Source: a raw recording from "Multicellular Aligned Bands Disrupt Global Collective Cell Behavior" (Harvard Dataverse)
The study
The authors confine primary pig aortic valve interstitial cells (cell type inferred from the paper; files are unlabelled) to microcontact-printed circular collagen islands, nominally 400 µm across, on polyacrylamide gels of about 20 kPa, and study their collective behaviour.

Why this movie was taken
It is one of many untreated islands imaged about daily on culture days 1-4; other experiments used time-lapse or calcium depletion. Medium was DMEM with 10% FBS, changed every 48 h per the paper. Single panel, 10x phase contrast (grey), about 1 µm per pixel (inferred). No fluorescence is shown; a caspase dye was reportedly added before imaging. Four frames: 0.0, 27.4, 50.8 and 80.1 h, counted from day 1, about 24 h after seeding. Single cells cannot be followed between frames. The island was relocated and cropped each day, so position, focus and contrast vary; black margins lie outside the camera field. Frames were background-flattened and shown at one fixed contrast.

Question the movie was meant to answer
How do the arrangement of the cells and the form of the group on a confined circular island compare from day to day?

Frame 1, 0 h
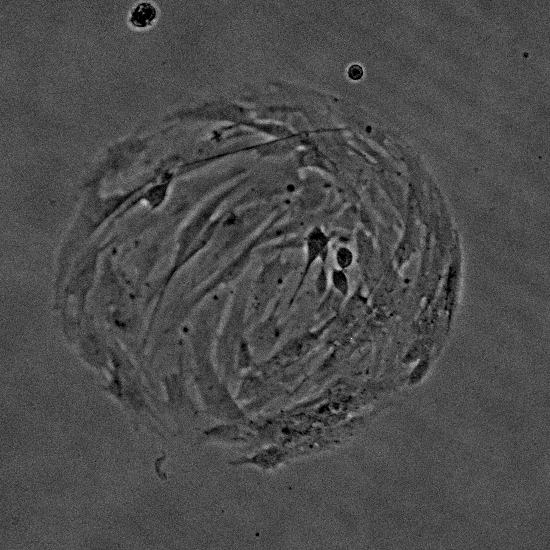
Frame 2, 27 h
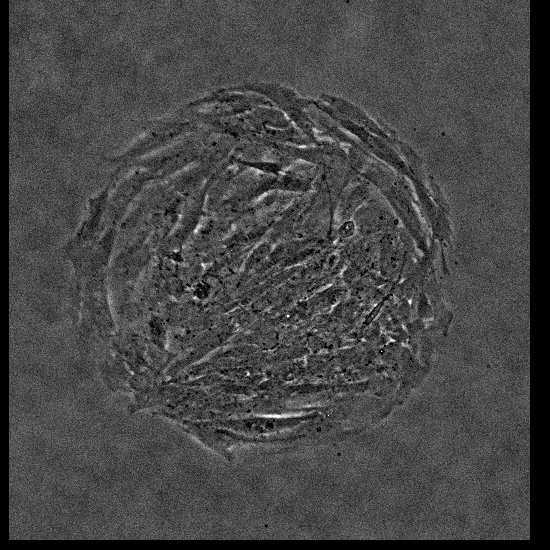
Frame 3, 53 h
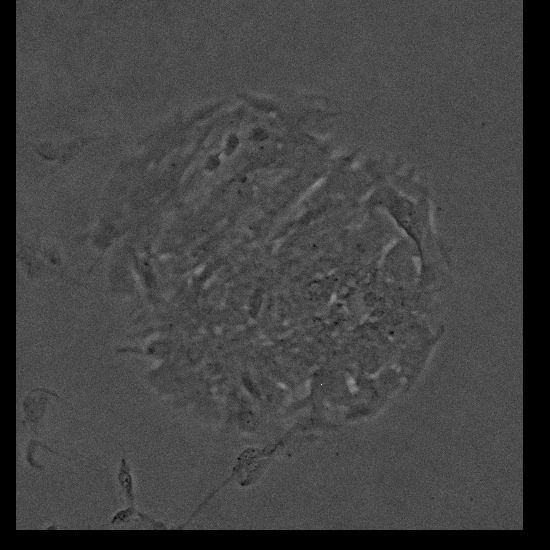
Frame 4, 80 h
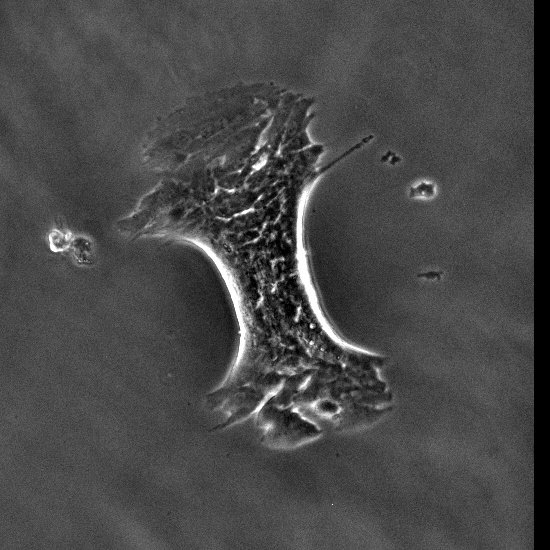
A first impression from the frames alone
The sheet fails at the two ends of its own cell axis and leaves a bridge lying across that axis. Frames: at 27 and 51 h the interior cells run obliquely from lower left to upper right. At 80 h the left cleft is centred lower than the right one, so the clefts face roughly lower left and right to upper right. The surviving bridge runs top to bottom with a slight opposite tilt, steeply across the old axis. Established: elongated contractile cells pull mostly along their length, so an aligned group loads the rim most at the ends of the shared axis. Inference: alignment turns a round, symmetric print into a two-pole load and selects where the sheet lets go. The texture in the waist then turns along the bridge, so the sheet's mechanical axis may swap by nearly a right angle. This extends an earlier summary point; the offset of the clefts and the change of axis add to it. One island cannot exclude chance or a patchy print.

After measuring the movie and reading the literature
Bridge across old cell axis: one patch only
On one round patch of heart-valve cells, two large bites opened by day 4 roughly, though not exactly, at the ends of the direction in which the cells had pointed, leaving a bridge across it; none of three other patches collapsed, and their rim gaps overall lie no closer to that direction than chance.

The tests this claim needs come first. It needs cleft bearings across many islands, traction maps and an image of the print. None was available. The one test that could be run on other islands, gap position against cell axis, came out at chance: 4 of 11 rim gaps in three islands lie within 30 degrees of the axis, where 3.7 are expected; at day 3 it is 2 of 8, at day 4 it is 2 of 3.

What is seen is a striking event in one of four islands. By 80 h a round island of valve cells has become an hourglass, with about half the disc emptied by two smooth, bright-edged bites and tissue pinned on the top and bottom arcs. On days 2 and 3 the interior ran lower left to upper right at about 26-44 degrees, with modest order. The bites are centred at about 14 and 201 degrees and the missing area has an axis of 17-18 degrees for every circle tried. The mismatch is 8-27 degrees; random bites would come within 22 degrees about one time in four. The bridge, at 107 degrees, is steep across the old axis but not square to it.

The turn of cells along the bridge holds only in the narrow waist, and weakly; the upper waist still reads 28-33 degrees. That retained slant argues against a rotated crop. Single flattened phase images, with no averaging or projection, cannot produce half-empty discs, though halos exaggerate edges.

A mechanism would predict cells meeting the rim end-on where it later failed. In the main island this tendency is in the right direction at frames 2 and 3, with p between 0.03 and 0.17, uncorrected; it is not significant in the other islands.

The others are mixed. In 8-2 a day-4 gap opens 22 degrees from one band end and a bright patch lifts near the other; in 4-2 one end is loosened and the other intact; in 28-2, strongly banded, the counted gap is 51 degrees away. The least aligned island is the one that collapsed.

Contractile retraction of fibroblast-like sheets is known, and released aligned sheets shrink most along their alignment (PMC13274700; PMC8478414). Possibly new is the step that the group's own axis selects the failure sites on a round print. The data leave that open and do not support it beyond one island. The source paper concerns aligned bands but could not be read, so it may already address this.

My reading: retraction is the likely process; its cause and direction are untested, and chance or uneven adhesion is the leading rival.

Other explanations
1. Chance orientation, uneven adhesion or patchy print: about 50%. Fits the chance-level gap positions (4 of 11) and P about 0.24 for the main island. Against: the two main clefts are nearly opposite (14 and 201 deg). The print was not imaged, so untested.
2. Local rim failure, then elastic retraction, with the second cleft opposite the first because of load shift: about 30%, can combine with 1 or with alignment. Fits a weakly aligned, collapsing island and a possible 51 h recess; sequence not recorded.
3. Fixed dish direction (medium change, handling): about 10%. Day-4 gaps at 14/201 (main), 124 (8-2), 166 (4-2) and 26-27 deg (28-2) are not one bearing, though main and 28-2 are close. Island 22-1 could not be opened.
4. Crop rotation, wrong island, processing: under 5% for the clefts. No frame averaging or projection; each frame is a single flattened phase image. Flattening and phase halo can darken and brighten cleft edges but cannot empty half the disc. Crops differ daily; the retained 28-33 deg texture argues against rotation.
5. Waist texture as passive compression or halo, not a swap of mechanical axis: about even; halo distances were varied but there is no traction.

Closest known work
Nearest opened: PMC13274700 (passages). Aligned NIH-3T3 sheets on PDMS peel from the edges, spontaneously at very high density, and contract more along the director than across it (0.70 v 0.49). Same: aligned fibroblast-like sheet retracting. Differs: scalpel-released, imposed stripes, whole-sheet peeling. Left as possibly new: the self-chosen axis on a symmetric print selecting where the rim fails; this dataset does not show it.
PMC8478414 (opened, passages): fibroblast (REF) monolayers retract to the centre on soft substrates, likened to active dewetting. Same: confined contractile retraction. Differs: no two-pole failure in passages read.
PMC10008632 (opened, passages): contractile smooth muscle sheets open holes modelled as brittle fracture. Same: self-generated tension breaks a sheet. Differs: no confinement; hole site not tied to the axis in passages read.
PMC13469578 (opened, passages): model of epithelial hole formation at nematic defects. Differs: theory, epithelium.
PMC11059169 (not opened, abstract): contractile stress can be misaligned with cell shape in epithelium, a caution for inferring load from axis.
PMC10778193 (opened for a term check only): valve-cell spheroids from the same group; not about this.

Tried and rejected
Withdrawn as evidence: '3 of 4 islands within 22 deg, P 0.048' (post hoc cut-off; one gap per island; day-3 gaps left out). Replaced by all counted gaps: 4 of 11 against 3.7 expected.
First gap detector missed the plain day-4 gap in 8-2, so its zeros were discarded; the second finds it but misses small notches at the ends of the 28-2 band (size cut) and may count thin, low-contrast tissue at day 3 as gap, which could add false off-axis gaps.
First main-island mask at frame 3 caught stray cells; circles were then set by eye. R 190 px merges the clefts, yet the missing-area axis stays at 17 deg.
Waist texture recomputed at four distances from the bright edge.
End-on test with rotation null: frame 2 in 8-2 gives p 0.07, but the same test at frame 3 gives 0.22 and 4-2 and 28-2 give 0.28-0.57. Rotation nulls on one island have little power.
Not possible: all untreated islands, traction maps, print image, raw-field orientation, frames between 51 and 80 h, island 22-1.

